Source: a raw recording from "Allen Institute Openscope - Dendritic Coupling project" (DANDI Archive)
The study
Mice were habituated to Gabor-patch sequences and natural movies whose patterns were violated in later sessions. The collection was made to ask whether coupling between apical dendrites and cell bodies depends on how well visual input matches predictions.

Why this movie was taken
It samples a Gabor session with occasional violations. Awake, head-fixed female mouse 647715 (Rbp4-Cre;Camk2a-tTA;Ai93, 155 days), free to run on a wheel; lateromedial visual area (LM). Layer 5 pyramidal neurons express GCaMP6f (brighter when calcium rises with activity). Two-photon, two planes at once: left, nominal 40 µm, aimed at apical dendrites; right, nominal 358 µm, aimed at cell bodies. A bright cell can ghost at the same spot in the other panel (crosstalk). Clip 0 to 50.12 s, 160 frames, each averaging 3 raw frames at 9.5 Hz (about 0.3 s), which blurs fast events. Gabor sequences ('rotate' block) run throughout: four 0.3 s images, then 0.3 s blank, every 1.5 s. Surprise sequences: 7.8–10.5 and 25.8–31.5 s. Running averages 20–30 cm/s. Motion-corrected and denoised by the authors; fixed contrast set separately per panel, gamma 0.7; scale not recorded; view may be rotated or mirrored.

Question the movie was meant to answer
Does activity in either plane change over time, and does any change relate to regular or surprise sequences or to the other plane?

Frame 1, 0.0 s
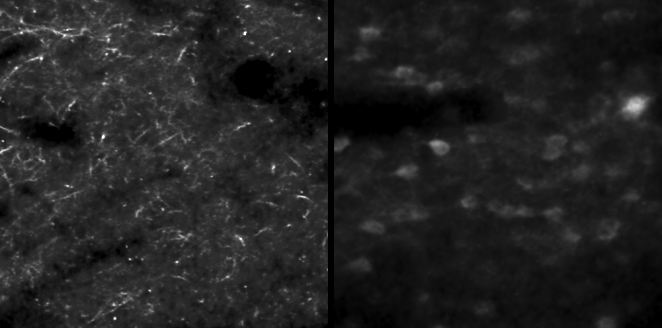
Layer 5 pyramidal neurons in this mouse's visual area LM span both planes: their cell bodies lie deep, and their apical dendrites climb to the surface and branch into tufts in layer 1. From other work, feedforward input arrives largely on basal and perisomatic dendrites, while feedback from higher areas arrives heavily on the tuft. Backpropagating spikes and dendritic calcium spikes can link the two ends, so the experiment asks whether that link changes when a Gabor sequence breaks its expected pattern.

The shallow plane cuts the tuft mesh into short branches and bright puncta, probably spines, varicosities or branches crossing the plane. In the deep plane, scattered cell bodies, some with dim centres, fit GCaMP6f that fills the cytoplasm but is kept out of the nucleus. The unlabelled dark gaps are most likely blood vessels, including a long one running between the somata. A branch cannot be assigned to a soma from these two sections alone.

Regular sequences are already running, yet most somata are dim and one is much brighter than the rest. That cell may be firing, or may simply hold more indicator or resting calcium; one frame cannot separate these, so this serves as the baseline.

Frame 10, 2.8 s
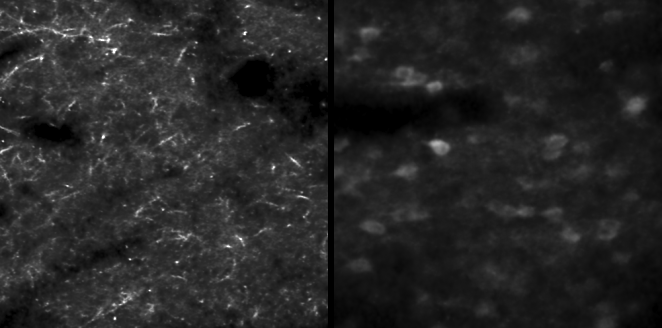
Individual layer 5 neurons are firing in brief, staggered bouts rather than as a population. The brightest soma loses half of its excess GCaMP6f signal in about 0.7 s, then fades more slowly, so much of its brightness was a calcium transient that began before the clip and is still clearing. Meanwhile the soma on one side of the long vessel peaks near 0.9 s and fires again at 2.2 s, while the one on its opposite edge peaks at 1.3–1.6 s and halves within about 0.4 s. The quick fall fits a short burst and ordinary GCaMP6f clearance; the second rise in the first cell shows renewed spiking rather than one slow decay.

In the tuft plane, several scattered short branches stand out at 2.8 s, after those somatic peaks. They could reflect local dendritic input or backpropagating spikes; the surrounding mesh stays nearly steady and in place, so a depth shift during running is less likely, though not excluded. All of this occurs during regular sequences, so it marks ongoing variability, without evidence of coupling.

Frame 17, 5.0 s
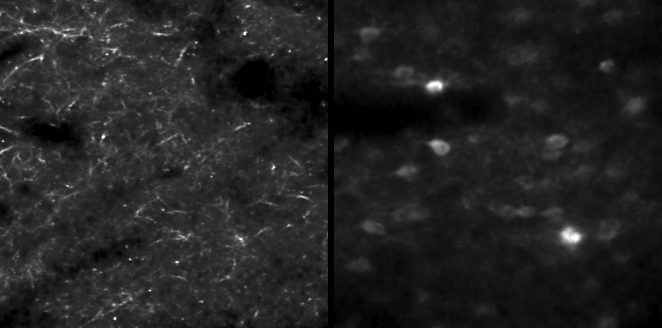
Layer 5 neurons keep firing in separate bouts, and a tuft branch now shows a clear calcium event of its own. In the shallow plane, one short branch and its thinner continuation brighten at 3.5 s, peak at 3.8 s and are back near baseline by 4.4 s; several other short branches scattered around it brighten more weakly at 3.8 s. They may be parts of one tuft that cross this plane, or separate dendrites with shared input. A soma at almost the same lateral position as the brightest branch brightens at 3.8 s, eases, then flares more strongly at 5.0 s without a matching branch event. Crosstalk alone fits poorly, since each can be bright without the other. The two could belong to one cell, with tuft input or a dendritic spike preceding somatic firing, but their connection is untraced and one pairing proves nothing.

Elsewhere, the upper of two touching somata peaks at 3.5 s while its partner stays dim, so firing is cell-specific. The soma on the vessel edge rises at 4.7 s and flares at 5.0 s. All this still falls within regular sequences, so strong events need no surprise.

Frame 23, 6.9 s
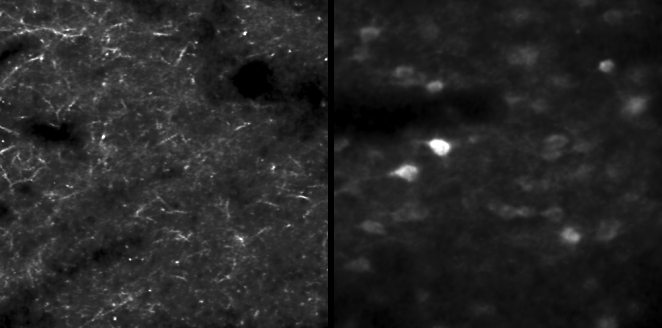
Layer 5 firing passes from one set of cells to another, still without recruiting the population. The lower soma that flared at 5.0 s stays bright through 5.4 s, then decays over about a second, as does the vessel-edge soma. Meanwhile, a soma at the bottom margin lights up from 5.4 to 6.0 s and fades, and a small soma far from the vessel climbs to a peak around 6.3–6.6 s.

The largest change comes last: two neighbouring somata beyond the vessel, quiet at 6.6 s, flare together at 6.9 s. A rise within one averaged frame fits a burst of spikes. Their shared timing could reflect common input, a running-related signal or chance; most other somata stay dim, so a global brightness or focus change is unlikely.

The tuft plane shows no matching event beyond its flicker, though these cells' tufts may lie outside the section. The paired flare precedes the surprise sequences at 7.8 s, so it is not a response to them.

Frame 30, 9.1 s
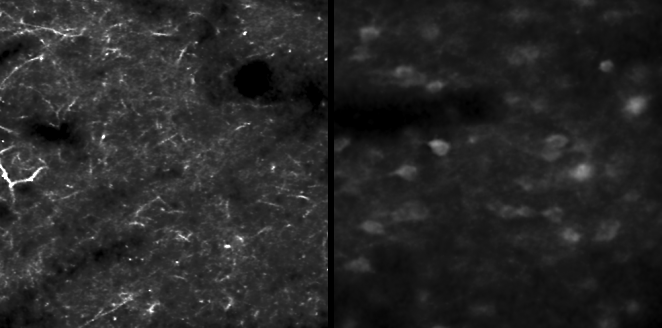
Layer 5 neurons keep handing activity from cell to cell, and the tuft plane now shows its strongest event so far. The paired somata stay bright at 7.3 s, then lose calcium at different rates; the lower one is already falling at 7.6 s, so that shared bout ends before the surprise sequences begin. Also before 7.8 s, a soma near the lateral edge and the upper of the two touching cells brighten. By 8.2 s another soma and a nearby, non-overlapping tuft patch are bright, both fading by 8.5 s.

A forked dendrite brightens at 8.8 s and much more at 9.1 s, in both arms and the stem. Branch-wide calcium suggests a dendritic spike or backpropagating burst rather than isolated synaptic input. No soma flares directly below it, arguing against crosstalk; a distant soma brightens at 9.1 s, but no link is traceable. The branch event falls within the surprise period, yet one occurrence cannot show that surprise caused it, and there is no population-wide response.

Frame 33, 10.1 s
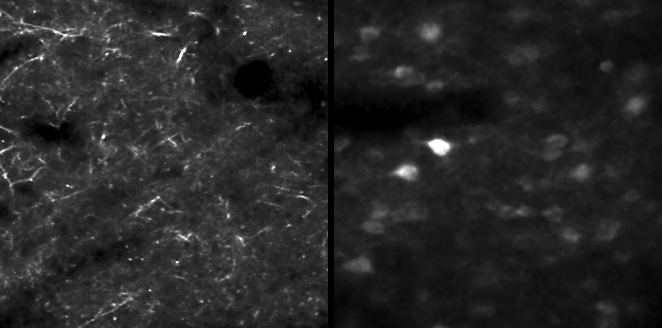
The neighbouring layer 5 somata beside the vessel, apparently the same pair that flared at 6.9 s, fire together again. Both lie near their lowest calcium through 9.5 s, rise at 9.8 s and flare at 10.1 s, the upper one most, suggesting spiking builds over several hundred milliseconds. Repeated co-activation makes shared input more likely than chance, perhaps similar tuning, though running could also drive it. This flare falls within surprise sequences, but the earlier one came during regular ones, so surprise is not required.

In the tuft plane, the forked dendrite is still bright at 9.5 s and has lost more than half of its excess calcium by 9.8 s, in stem and arms together, supporting one branch-wide event. The mid-lateral soma that began to rise at 9.1 s peaks at 9.5 s and then decays, one averaged frame behind the fork; that order could reflect tuft-led firing or simply faster calcium kinetics in a thin dendrite. The fork fades before the pair flares, giving no sign that it drove them. At 10.1 s, short branches near the large vessel brighten while a separate soma across the long vessel lights up. That coincidence could reflect shared drive, but no connection is traceable.

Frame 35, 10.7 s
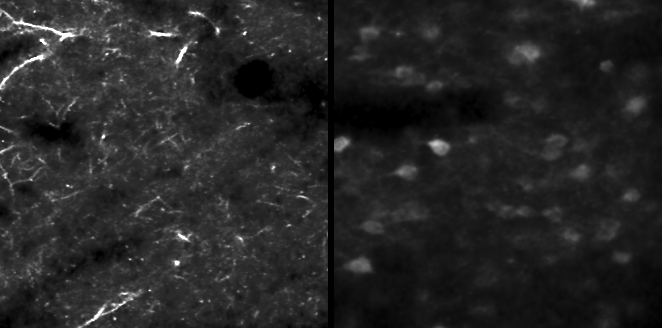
The tuft plane now shows its most widespread event so far. Short branches near the large vessel and a long corner branch strengthen by 10.4 s; by 10.7 s a second corner branch and a distant branch at the opposite margin are bright too. Most of the mesh stays steady and one mid-field branch dims, so a depth shift fits poorly. Calcium along whole lengths suggests dendritic spikes or backpropagating bursts, perhaps in one wide-spreading tuft, or in several cells receiving shared feedback or running-related drive.

As these dendrites rise, the paired somata lose calcium, so the pair is not simply tracking them. A lower soma peaks at 10.4 s, then several separate somata brighten at 10.7 s, including one at the field edge beside the vessel and one at the top margin. Tuft activity before somatic activity is suggestive, but no branch is traced to a soma. The dendritic rise begins during the surprise period and strengthens as it ends, so the timing cannot identify the trigger.

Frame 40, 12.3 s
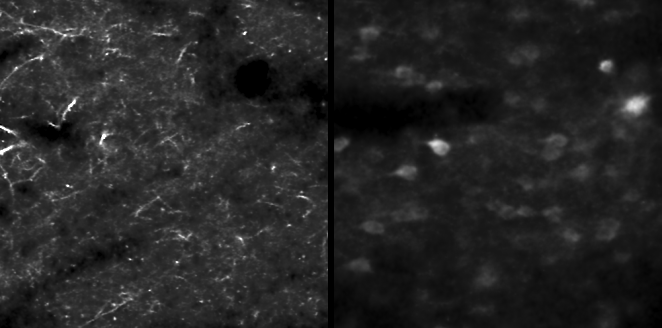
The widespread tuft event ends in stages, while layer 5 somatic firing carries on in other cells. The short branches near the large vessel, first to rise, are already fading at 11.0 s; the corner branches and the distant branch keep most of their calcium then and collapse by 11.3 s. Earlier onset and earlier decay near the vessel suggest at least two activated groups, probably different tufts or one tuft and a separate dendrite, over a single unit. The soma at the top margin and the one at the field edge beside the vessel both reach their peaks at 11.0 s, as the corner branches are still bright; shared drive or a common parent is possible, but one event cannot show it.

The two neighbouring somata beside the long vessel, apparently the same pair as before, dip at 11.0 s, rise together at 11.3 s, peak near 11.7 s and then decay. This third joint bout comes after regular sequences have resumed, strengthening the case for shared input that needs no surprise. The small lateral soma fires next, peaking at 12.0 s.

At 12.3 s a larger lateral soma flares abruptly, probably a spike burst, while different tuft branches light up, including a fork beside a dark vessel gap. They do not overlap that soma's position, so its ghost cannot explain them, but coincidence alone does not show coupling.

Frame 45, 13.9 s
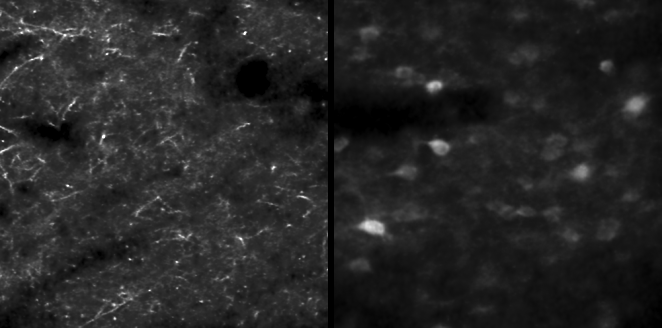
Layer 5 firing keeps passing between cells after the latest tuft event subsides. The fork beside the vessel gap and the edge branches near it stay bright through 12.6 s and lose most of their calcium by 12.9 s, while the large lateral soma decays over a similar period; that shared time course does not by itself link them.

A separate tuft event follows. The field-edge fork that was active at 8.8–9.5 s relights at 12.9–13.2 s, more weakly and mainly in one arm, then is dim by 13.6 s. The mid-lateral soma, which also rose with the fork's earlier event, brightens at 12.9 s and peaks at 13.2 s. A second joint event makes a common parent cell, or input shared by two cells, more plausible. The partial filling of the fork could mean a weaker dendritic event or incomplete backpropagation.

The upper soma of the repeatedly co-active pair climbs to a peak at 12.9 s while its neighbour stays dim. This tempers the shared-input reading: any common drive does not always fire both cells. The vessel-edge soma peaks at 13.6 s, and a lower soma flares within one frame at 13.9 s, consistent with a spike burst. These last bouts have no obvious tuft counterpart and occur during regular sequences.

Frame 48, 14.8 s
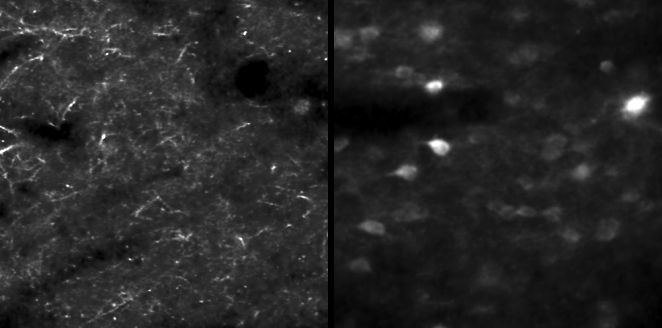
The co-active layer 5 pair beside the long vessel fires again, this time slightly staggered. The upper soma flares at 14.2 s and its neighbour peaks at 14.5 s, as the lower soma from 13.9 s decays. A lag of about one averaged frame fits shared drive reaching cells with different excitability, but sequential, independent firing is also possible.

The large lateral soma then climbs from 14.5 s to an intense flare at 14.8 s, with the vessel-edge soma and cells near the top margin also brighter. The round, speckled patch growing in the tuft plane at the lateral soma's exact position is probably crosstalk, since its outline is soma-like rather than dendritic.

The fork beside the vessel gap and nearby edge branches, which do not overlap that soma, brighten modestly at 14.8 s. If this is the lateral cell that flared with them at 12.3 s, the repeat makes linkage or shared input more plausible, though still unproven. Regular sequences continue, so surprise is not needed.

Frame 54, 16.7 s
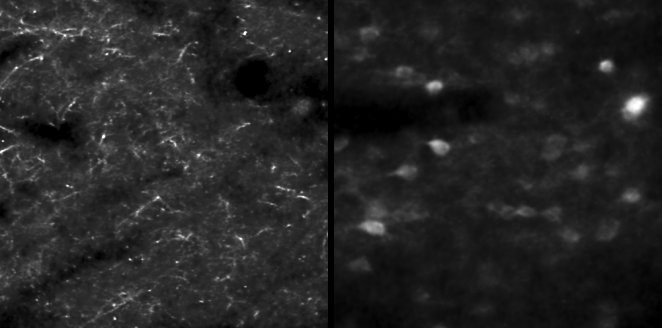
The large lateral layer 5 neuron holds high somatic calcium for nearly two seconds, far longer than GCaMP6f usually takes to decay after one short burst, so it probably keeps spiking. Its shallow-plane patch persists with it, supporting crosstalk. The fork beside the vessel gap instead weakens after 15.1 s, which tempers the suggested link: tuft calcium may fall while somatic firing continues, or the fork may belong to another cell.

The upper soma of the often co-active pair flares at 15.8 s while its neighbour stays dim, again showing that shared drive does not always fire both. A soma in the lower row peaks in the same frame. A mid-field oblique branch also brightens at 15.8 s and stays high through about 16.1 s; it overlaps neither soma, so crosstalk is unlikely, but its parent is unknown.

Firing then moves on: a cell beyond the vessel peaks at 16.1 s, the small lateral soma rises from 16.4 s, and a lower soma flares at 16.7 s. This turnover occurs during regular sequences.

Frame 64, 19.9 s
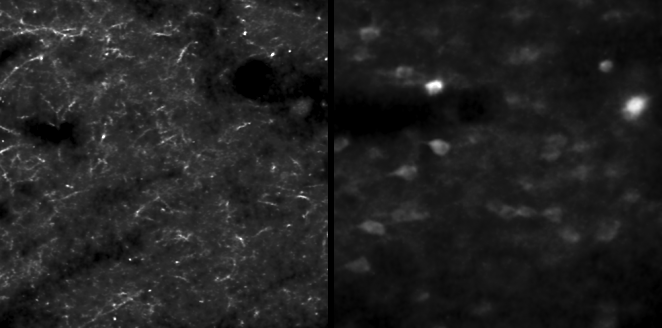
The repeatedly co-active layer 5 pair beside the long vessel fires in near synchrony again: both somata rise by 17.3 s, flare at 17.7 s, fall by 18.3 s, hold a shoulder to about 18.9 s and then decline together. Matching rise, shoulder and decay strengthen the case for shared drive, perhaps common visual input or running-related excitation, even though the upper cell has sometimes fired alone. The shoulder probably reflects weaker continued spiking.

The large lateral neuron fires anew with them. Its calcium dips by 17.3 s, climbs from 17.7 s and peaks at about 18.0 s before falling to half over the next two to three seconds, so its long bright period is made of repeated bouts, not one slow decay. Other cells keep their own timing: the lower soma peaks at 17.0 s and decays, a small cell near the bottom brightens briefly at 17.7 s, and the vessel-edge soma flares at 19.9–20.2 s.

The tuft plane shows no widespread event. The edge branches that accompanied the lateral soma at 12.3 and 14.8 s brighten modestly at 17.7–18.0 s, while the gap-side fork barely responds, so somatic firing reaches these branches unevenly if they share a cell. Regular sequences run throughout.

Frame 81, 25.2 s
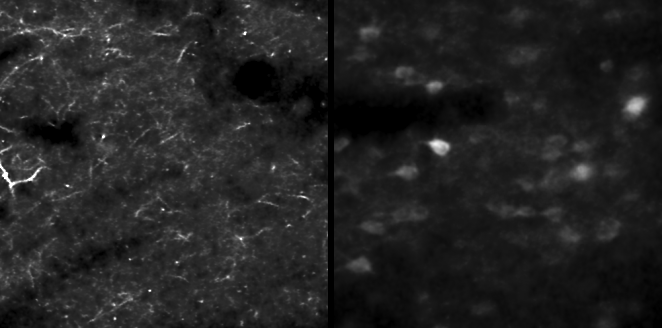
Tuft dendrites now produce two intense, spatially restricted calcium events while layer 5 somata continue their own turnover. At 22.4–22.7 s the short branches near the large vessel, active before at 10.4 s, flare together, then mostly recover by 23.3 s. At 24.9–25.2 s the field-edge fork seen at 8.8–9.5 s lights up again in stem and both arms while most of the mesh stays unchanged. Both suggest branch-wide dendritic spikes or backpropagating bursts. No bright soma underlies either site, so crosstalk is unlikely.

The mid-lateral soma begins to rise as the fork peaks at 25.2 s, its third pairing with this fork after 9.1 and 13.2 s. Repetition favours one parent cell or strong shared input over chance. With the vessel-side branches, a soma near the bottom margin peaks in the same frame, as at 10.4 s, and the margin soma beside the long vessel peaks at 23.0 s; the bottom cell fires again at 24.0 s without those branches, so that link is weaker.

The large lateral neuron refires at 23.0 and 24.0–24.3 s while the gap-side fork stays dark, so its spiking does not always reach that fork, if it is theirs at all. The upper pair soma fires separate bouts at 22.1 and 23.6 s, the second with the vessel-edge soma. Both tuft events precede the surprise sequences at 25.8 s.

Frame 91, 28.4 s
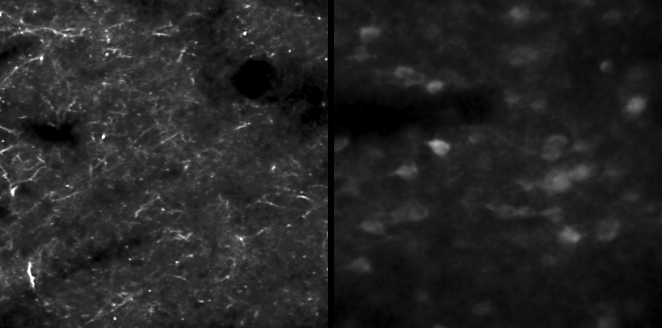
Layer 5 somata keep taking turns as the surprise sequences begin, while tuft calcium stays confined to a few branches. The forked dendrite is still bright at 25.8 s, weakens in stem and arms by 26.2 s and is largely recovered by 26.8 s, as expected for one branch-wide event that began before the surprise. The mid-lateral soma paired with it peaks at 25.8 s, up to two averaged frames behind, and decays more slowly.

At 28.1–28.4 s another short edge branch lights intensely, with a smaller spot on the fork's stem. A soma lies almost beneath the branch, but it is dim, so a somatic ghost is unlikely. In the same two frames a broader, out-of-focus cell beside the mid-lateral soma rises and falls with both tuft sites. One parent cell or shared drive could explain all three, and this event does lie within the surprise period, though a single case cannot tie it to surprise.

The upper pair soma fires at 26.2 s and again near 27.1 s, and a lower soma is bright at 27.4 s. Each cell starts or decays at its own time, so surprise onset brings no visible population-wide burst, though it could still affect single cells.

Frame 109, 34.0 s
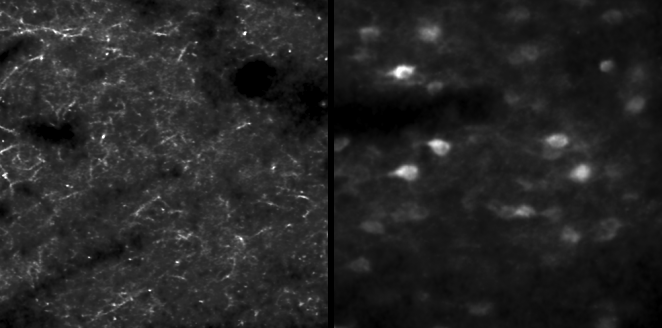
Layer 5 somata, after taking turns for most of this interval, reach their broadest coincident activation so far, just over two seconds after the surprise sequences end. Recruitment takes about 0.3 s: the soma across the long vessel and one above it flare at 33.7 s, then at 34.0 s both members of the often co-active pair, the upper of the two touching cells, the mid-lateral soma and a mid-field cell join. The lower touching cell and many others stay dim, so a global focus change is unlikely. Common visual or running-related drive could recruit this subset, but a single delayed occurrence cannot be tied to surprise.

Earlier, a lower soma flares at 29.3 s and decays, two small somata are active at 30.0–30.3 s, and both pair members brighten modestly at 30.9–31.2 s. From 30.9 to 31.5 s one arm of the field-edge fork fills with calcium, and the mid-lateral soma follows, reaching its peak at 31.8–32.2 s. This further pairing begins during surprise sequences, whereas others did not, so the link between these two sites does not depend on surprise.

Scattered small branches brighten at 29.3 s and settle by 30.3 s; one short branch flares at 32.2 s above a dim soma and mostly recovers by 32.8 s, so its calcium is probably dendritic. At 34.0 s the tuft shows at most a slight rise in that fork arm, so most of these somata fire without visible tuft calcium here.

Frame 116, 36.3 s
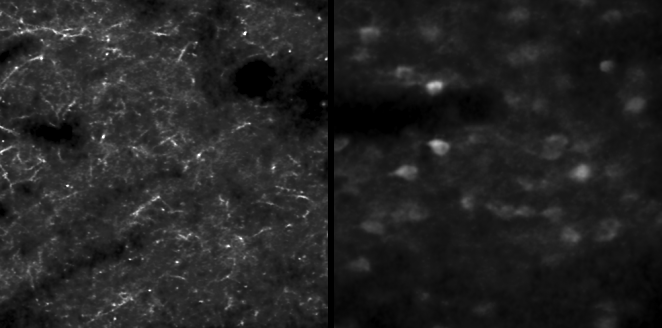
The subset of layer 5 neurons recruited together at 34.0 s separates quickly, so its shared drive was probably brief and each cell then followed its own inputs. The mid-field cell and the soma across the long vessel have lost much of their calcium by 34.4 s, and the upper touching cell by 34.7 s. The mid-lateral soma peaks at 34.4 s and declines slowly.

The co-active pair keeps firing: both somata stay raised through 34.7 s, flare together at 35.3 s and decline by 36.3 s. This fits renewed spiking rather than slow decay alone. The vessel-edge soma climbs from 35.6 s to its brightest at 36.3 s, as the pair quietens.

In the tuft plane, the mid-field oblique branch strengthens modestly from 35.3 s and stays raised at 36.3 s. It overlaps neither pair soma, while a dim soma near its position appears only at 35.9 s, so a somatic ghost is unlikely. Shared drive with the pair is possible, but parentage is unknown. All this occurs during regular sequences.

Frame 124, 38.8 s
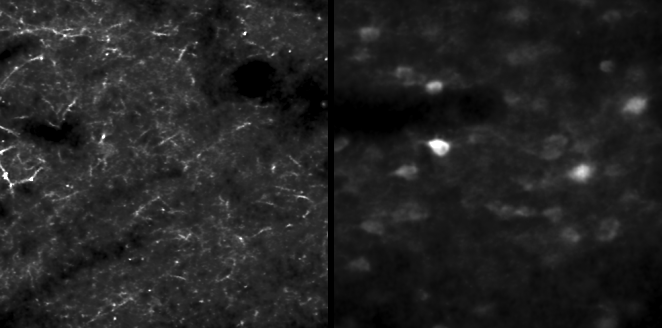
A branch-wide calcium event returns in the tuft while a few layer 5 somata fire anew, all during regular sequences. The fork at the field edge, the one active at 25.2 s, brightens in stem and arms by 38.5 s and fills further at 38.8 s, as expected for a dendritic spike or backpropagating burst. No bright soma lies beneath it, so crosstalk is unlikely.

The mid-lateral soma flares at 38.8 s, again with the fork's strongest calcium, as it did around 9, 13, 25 and 31 s. Every clear activation of this fork so far has come with this soma, whether the sequences were regular or surprising. That regularity makes one parent cell the simplest explanation, although tightly shared input to two cells would look the same and no branch is traced. The large lateral soma brightens more modestly in the same frame.

Elsewhere the vessel-edge soma peaks at 36.6 s and decays. Both members of the often co-active pair brighten at 37.2 s and ease by 37.8 s; then only the upper one flares, at 38.5–38.8 s, so any shared drive again fails to fire both. The mid-field oblique branch has faded since 36.3 s even as the upper pair soma flares, which weakens any link between them.

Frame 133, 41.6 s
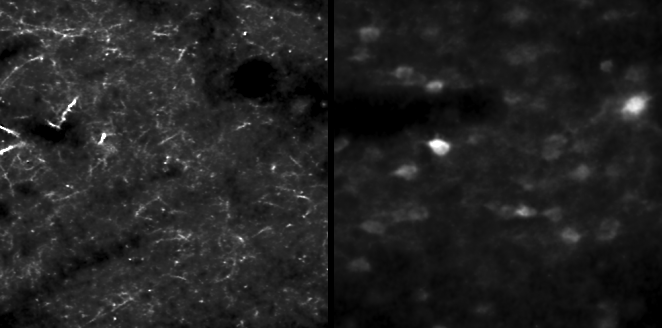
The large lateral layer 5 neuron and the tuft fork beside the vessel gap become active together strongly for the second time, after 12.3 s and a weaker case at 14.8 s. The fork, the nearby edge branches and a short branch close by fill with calcium from 41.3 s and peak at 41.6 s, while the soma climbs steeply over the same frames and a thin process leaving it becomes faintly visible. These tuft sites lie far from the soma, so crosstalk cannot explain them. Their offset is close, in length and direction, to that between the field-edge fork and the mid-lateral soma, as expected if apical dendrites climb obliquely through the tissue. That supports a common parent cell; the lateral soma's bouts at 23.0, 24.3 and 38.8 s, with little or no response in the fork, show that any coupling is incomplete. In V1, about 40% of layer 5 somatic events fade before the tuft, while nearly all tuft events appear at the soma (PMC6974354).

Earlier, the field-edge fork loses most of its calcium by 39.1–39.4 s, while the mid-lateral soma decays over seconds. The small lateral soma and a lower soma peak together at 39.7 s with no obvious tuft counterpart. The upper pair soma and a mid-field soma flare at 41.3 s as the fork begins to fill. This all happens during regular sequences.

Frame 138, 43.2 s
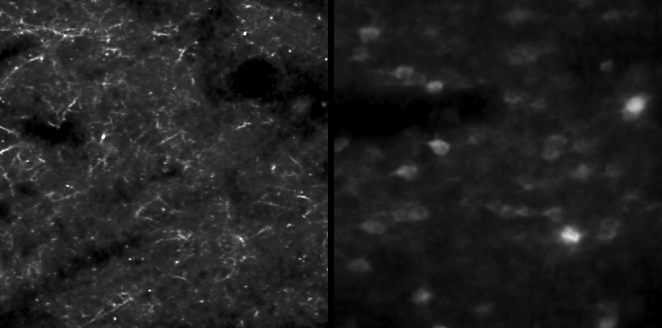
The tuft fork beside the vessel gap clears its calcium much faster than the large lateral layer 5 soma active alongside it. Fork, nearby edge branches and short branch have lost about half of their excess by 41.9 s, when the soma is only reaching its peak, and are mostly recovered by 42.2 s, while the soma stays intense through 42.2 s and is still raised at 43.2 s. The fork likewise faded first after 14.8 s. If they share a cell, the tuft may take part mainly at burst onset while somatic spiking continues. Thin dendrites can also clear calcium faster than a thick soma, so the mismatch does not rule out a common cell; separate cells with brief shared drive remain possible.

The vessel-edge soma brightens at 41.9–42.2 s as the upper pair soma decays, then fades. A lower soma flares at 43.2 s after a slight rise, as a small soma near the bottom brightens. No comparable tuft event accompanies these cells. Regular sequences continue, so this is ordinary turnover without surprise.

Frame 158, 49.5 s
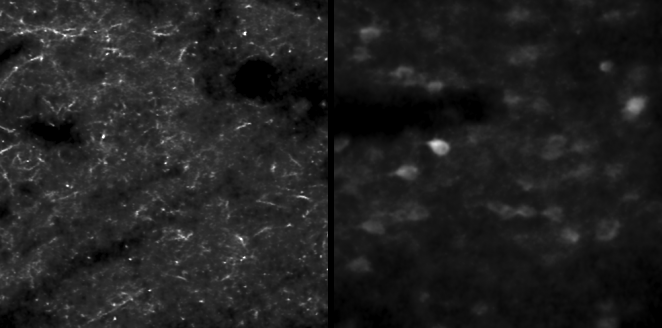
The large lateral layer 5 neuron fires renewed bouts instead of simply clearing calcium from its last one: its soma flares from 43.8 to 44.4 s, falls by half by about 46.3 s, then climbs again to nearly the same height at 47.0 s before declining. Repeated spiking on a raised calcium baseline would produce this pattern. At 44.1 s the tuft's corner branch and an edge branch near the vessel gap brighten slightly, then ease by 45.4 s. They lie far from the soma, so crosstalk cannot explain them, but the gap-side fork does not clearly flare with them, and none of these branches responds to the bout at 47.0 s. Strong somatic firing can therefore leave this tuft section nearly silent, which limits the case for tight coupling.

The often co-active pair first fires out of step: the lower soma peaks near 46.0 s and the upper at 46.6 s. The upper one then falls almost to baseline by 48.2 s, and both rise together to a peak at 48.9 s, so the pair's shared timing returns, again with no matching strong tuft event. The lower-row soma decays over seconds with a small new rise at 45.7 s. Regular sequences continue, so this ongoing turnover shows no surprise-specific change in either plane.

